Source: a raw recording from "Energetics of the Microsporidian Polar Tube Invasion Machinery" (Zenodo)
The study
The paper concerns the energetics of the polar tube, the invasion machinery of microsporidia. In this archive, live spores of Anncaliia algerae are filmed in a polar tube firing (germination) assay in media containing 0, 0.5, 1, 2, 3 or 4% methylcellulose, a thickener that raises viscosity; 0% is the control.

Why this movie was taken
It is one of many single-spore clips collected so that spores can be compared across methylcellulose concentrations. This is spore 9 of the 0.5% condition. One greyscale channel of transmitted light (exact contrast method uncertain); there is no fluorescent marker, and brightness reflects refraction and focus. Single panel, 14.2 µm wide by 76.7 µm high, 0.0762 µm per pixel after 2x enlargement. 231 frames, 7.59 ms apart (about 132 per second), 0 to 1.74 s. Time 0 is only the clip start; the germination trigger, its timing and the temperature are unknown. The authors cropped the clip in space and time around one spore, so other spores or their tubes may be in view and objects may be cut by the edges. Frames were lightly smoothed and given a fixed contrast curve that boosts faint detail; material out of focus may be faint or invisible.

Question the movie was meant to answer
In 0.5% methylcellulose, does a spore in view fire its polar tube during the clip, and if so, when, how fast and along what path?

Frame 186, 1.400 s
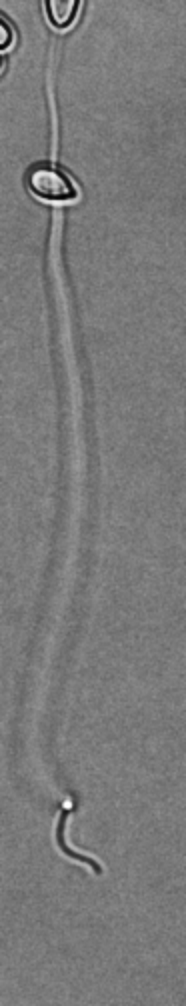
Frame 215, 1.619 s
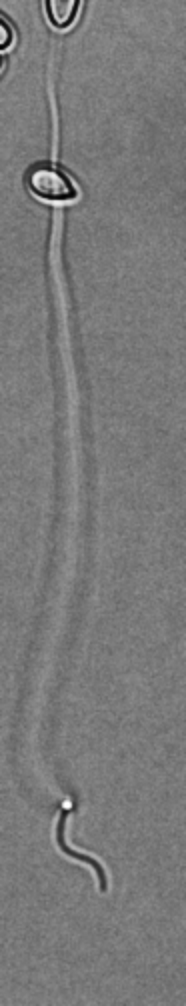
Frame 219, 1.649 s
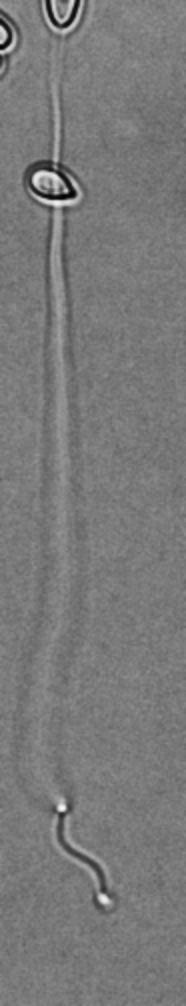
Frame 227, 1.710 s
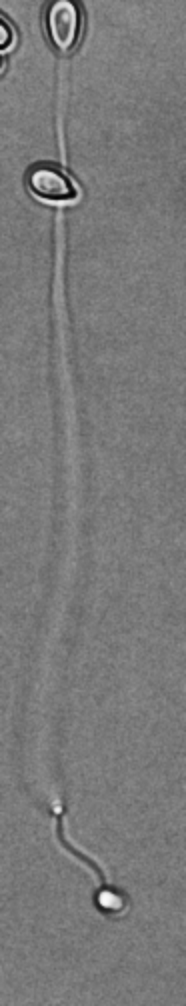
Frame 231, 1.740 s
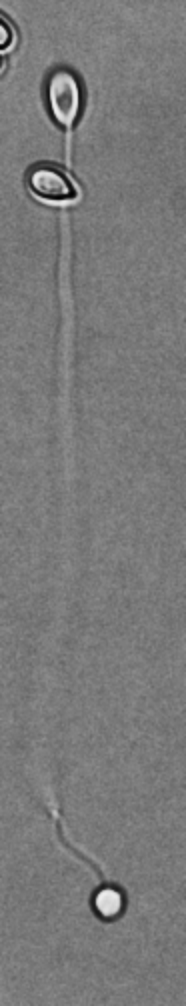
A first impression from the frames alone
The emerged sporoplasm seems too large, too soon, for a narrow rigid tube. Seen: a body grows from a small spot to a sphere about 2.6 µm across in about 0.1 s, then barely grows. A sphere that size holds about 9 µm³, so apparent volume rises at about 90 µm³/s. Established: undilated polar tubes are of the order of 0.1 µm wide. Calculation under that assumption: a 65 µm tube would hold only about 0.5 µm³, and the flow through it would have to exceed 10 mm/s, far above any speed seen here. Inference: the tube dilates several-fold while carrying cargo (about 0.4 µm wide would hold about 8 µm³), or the sporoplasm swells quickly with water after exit, or both. The diffraction rim inflates the diameter, so the volume is an upper-end estimate.

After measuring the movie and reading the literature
Parasite body emerges large through a stretchy tube
When this parasite fires its hair-thin tube, a ball about 1.8-2 micrometres across forms at the tip in about a tenth of a second, and in three of the four films where this was seen the tube was measured to fade at the same time, which fits, but does not prove, the already reported stretching of the tube around its cargo.

Microsporidia deliver their cell contents, the sporoplasm, through a polar tube usually described as about 100 nm wide. The first reader noticed that the body at the tip looks too large, too soon, for such a tube. The deciding tests, tube width and dry mass during exit, cannot be run on these movies.

The event is real. A spot appears at frames 217-218 and is round by frames 229-231. The stated size is too big. The bright core is 1.76 um at the last frame and the edge by zero-crossing is 1.98 um; only the diffraction rim reaches 2.4-3.0 um. Volume is about 3-4 um3 on those edges, possibly up to 7 if the rim minimum is the true edge, not 9. The clip ends before any plateau.

Emergence also occurs in 3 of 5 other movies opened. All 3 in-focus bodies end at 1.8-1.9 um core. The tube fades as the body grows in 3 of the 4 movies with a body, the fourth unmeasured: 37.6 to 14.7 in the 2% movie, and 47.7 to 20.3 in spore 8 while a neighbouring tube holds at 52-53. Fading is not specific, since one 0% tube lost and partly regained contrast with no body in view.

The best reading (inference, about 65%) is that sporoplasm already loaded in a distended tube is driven out quickly and rounds up. Published electron microscopy gives a mean loss of about 3.3 um3 per spore, near the corrected volume, and the source paper proposes wall buckling for the last push. A rigid 0.1 um tube remains unlikely: 65 um of it holds 0.5 um3 and flow would need 4-6 mm/s, while a 0.24-0.28 um lumen would store everything.

Measurements against simple delivery: after the 2% tube has faded fully, the body still gains about 32% in apparent volume; spore 3 gains about 20% late and then levels; both dim at the centre. Fast swelling could do this. So could focus, shape, the half-height threshold or the nonlinear contrast curve. There is no projection or averaging in time here, but the display curve, smoothing, 2x enlargement and diffraction rim do distort size and brightness; they cannot create the event itself.

Little is new. Cryo-EM in two other species shows cargo-filled tubes widening to 190-205 nm, reviews give up to 600 nm, and the nearest paper, on this species, states the size puzzle outright (PMC7526891). What is left is a millisecond growth curve in a few spores. Quantitative phase imaging would separate delivery from swelling.

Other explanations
1. Rapid water uptake after exit supplies much of the volume (about 20%). For: late growth of 20-32% in apparent volume after the tube has faded or the body has rounded (2 of 2 movies that run on, in focus); centre brightness falls while the body enlarges (2% movie 217 to 182; spore 3 205 to about 180); N. bombycis sporoplasms grow from 1.96 to 2.97 um over minutes. Against: published spore volume loss alone roughly accounts for the size; spore 3 is flat at 1.84-1.87 um over f169-176. A dimming centre also lowers the half-height threshold and so enlarges the core, and focus or shape change could do the same.
2. Size is mostly rim and defocus (about 10% as the full explanation; certain as a partial one). For: 2.6 um lies in the rim; out-of-focus spore 8 gives an inflated 3.5 um. Against: edge estimates agree in 3 of 3 in-focus bodies and exceed the reader's 1.3 um refutation limit.
3. Truly narrow rigid tube with millimetre-per-second flow (about 5%). For: the source paper computes with a 100 nm tube. Against: published nuclear speed is 270 um/s and cargo-filled tubes are wider in other species.
4. Tube fading is a focus or tension effect, not emptying. Supported by 0% spore 13 and by shell movement in the main movie; weakened, in 1 movie with a control, by the stable neighbouring tube of spore 8. It would weaken the link to emptying without changing the body size.

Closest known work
NEAREST: PMC7526891 (opened in part): same species; asks how a 2-3 um sporoplasm passes a 100 nm tube and shows circular cargo appearing at the tip after a static phase. No growth rate found in the passages read.
PMC10942582 (opened in part; source): same archive; spore volume loss and buckling-driven late expulsion; no body growth curve found.
PMC10931468 (opened in part): V. necatrix cryo-ET; tubes 60-190 nm, cargo-filled over 120 nm, tube volume quadrupled; static images, another species.
PMC10865828 (opened in part): N. bombycis; 80-110 nm empty, 120-205 nm with vesicles, 'elastic'; sporoplasm 1.96 to 2.97 um over minutes; another species, no millisecond imaging.
PMC10381864, PMC10468886 (opened in part; reviews): tube widens to 600 nm for cargo.
PMC7021473 (opened in part): N. bombycis sporoplasm 3.64 um after minutes, pear-shaped just after exit.
Not read: Frixione 1992 and Takvorian 2020, seen only in reference lists.
LEFT AS NEW: only the millisecond size curve with simultaneous tube fading, in a few spores.

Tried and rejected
Direct tube width: FWHM at or near the resolution limit, rejected as a dilation test. First 2%-movie spore, neighbour and tube measurements used wrong regions and are discarded; tube re-measured in a check. The a check spore box includes a neighbouring spore, so its slow fall is not used. Spore 8 body diameter rejected for defocus. Core before f218 rejected (captured the tube halo). Main-movie mid-tube contrast falls weakly (26.5 to 17.6) and is confounded by focus and shell movement. Spore emptying in the main movie is not testable because the shell is cut by the frame. Spore 3 and 1% spore 2 tube contrast were not measured.

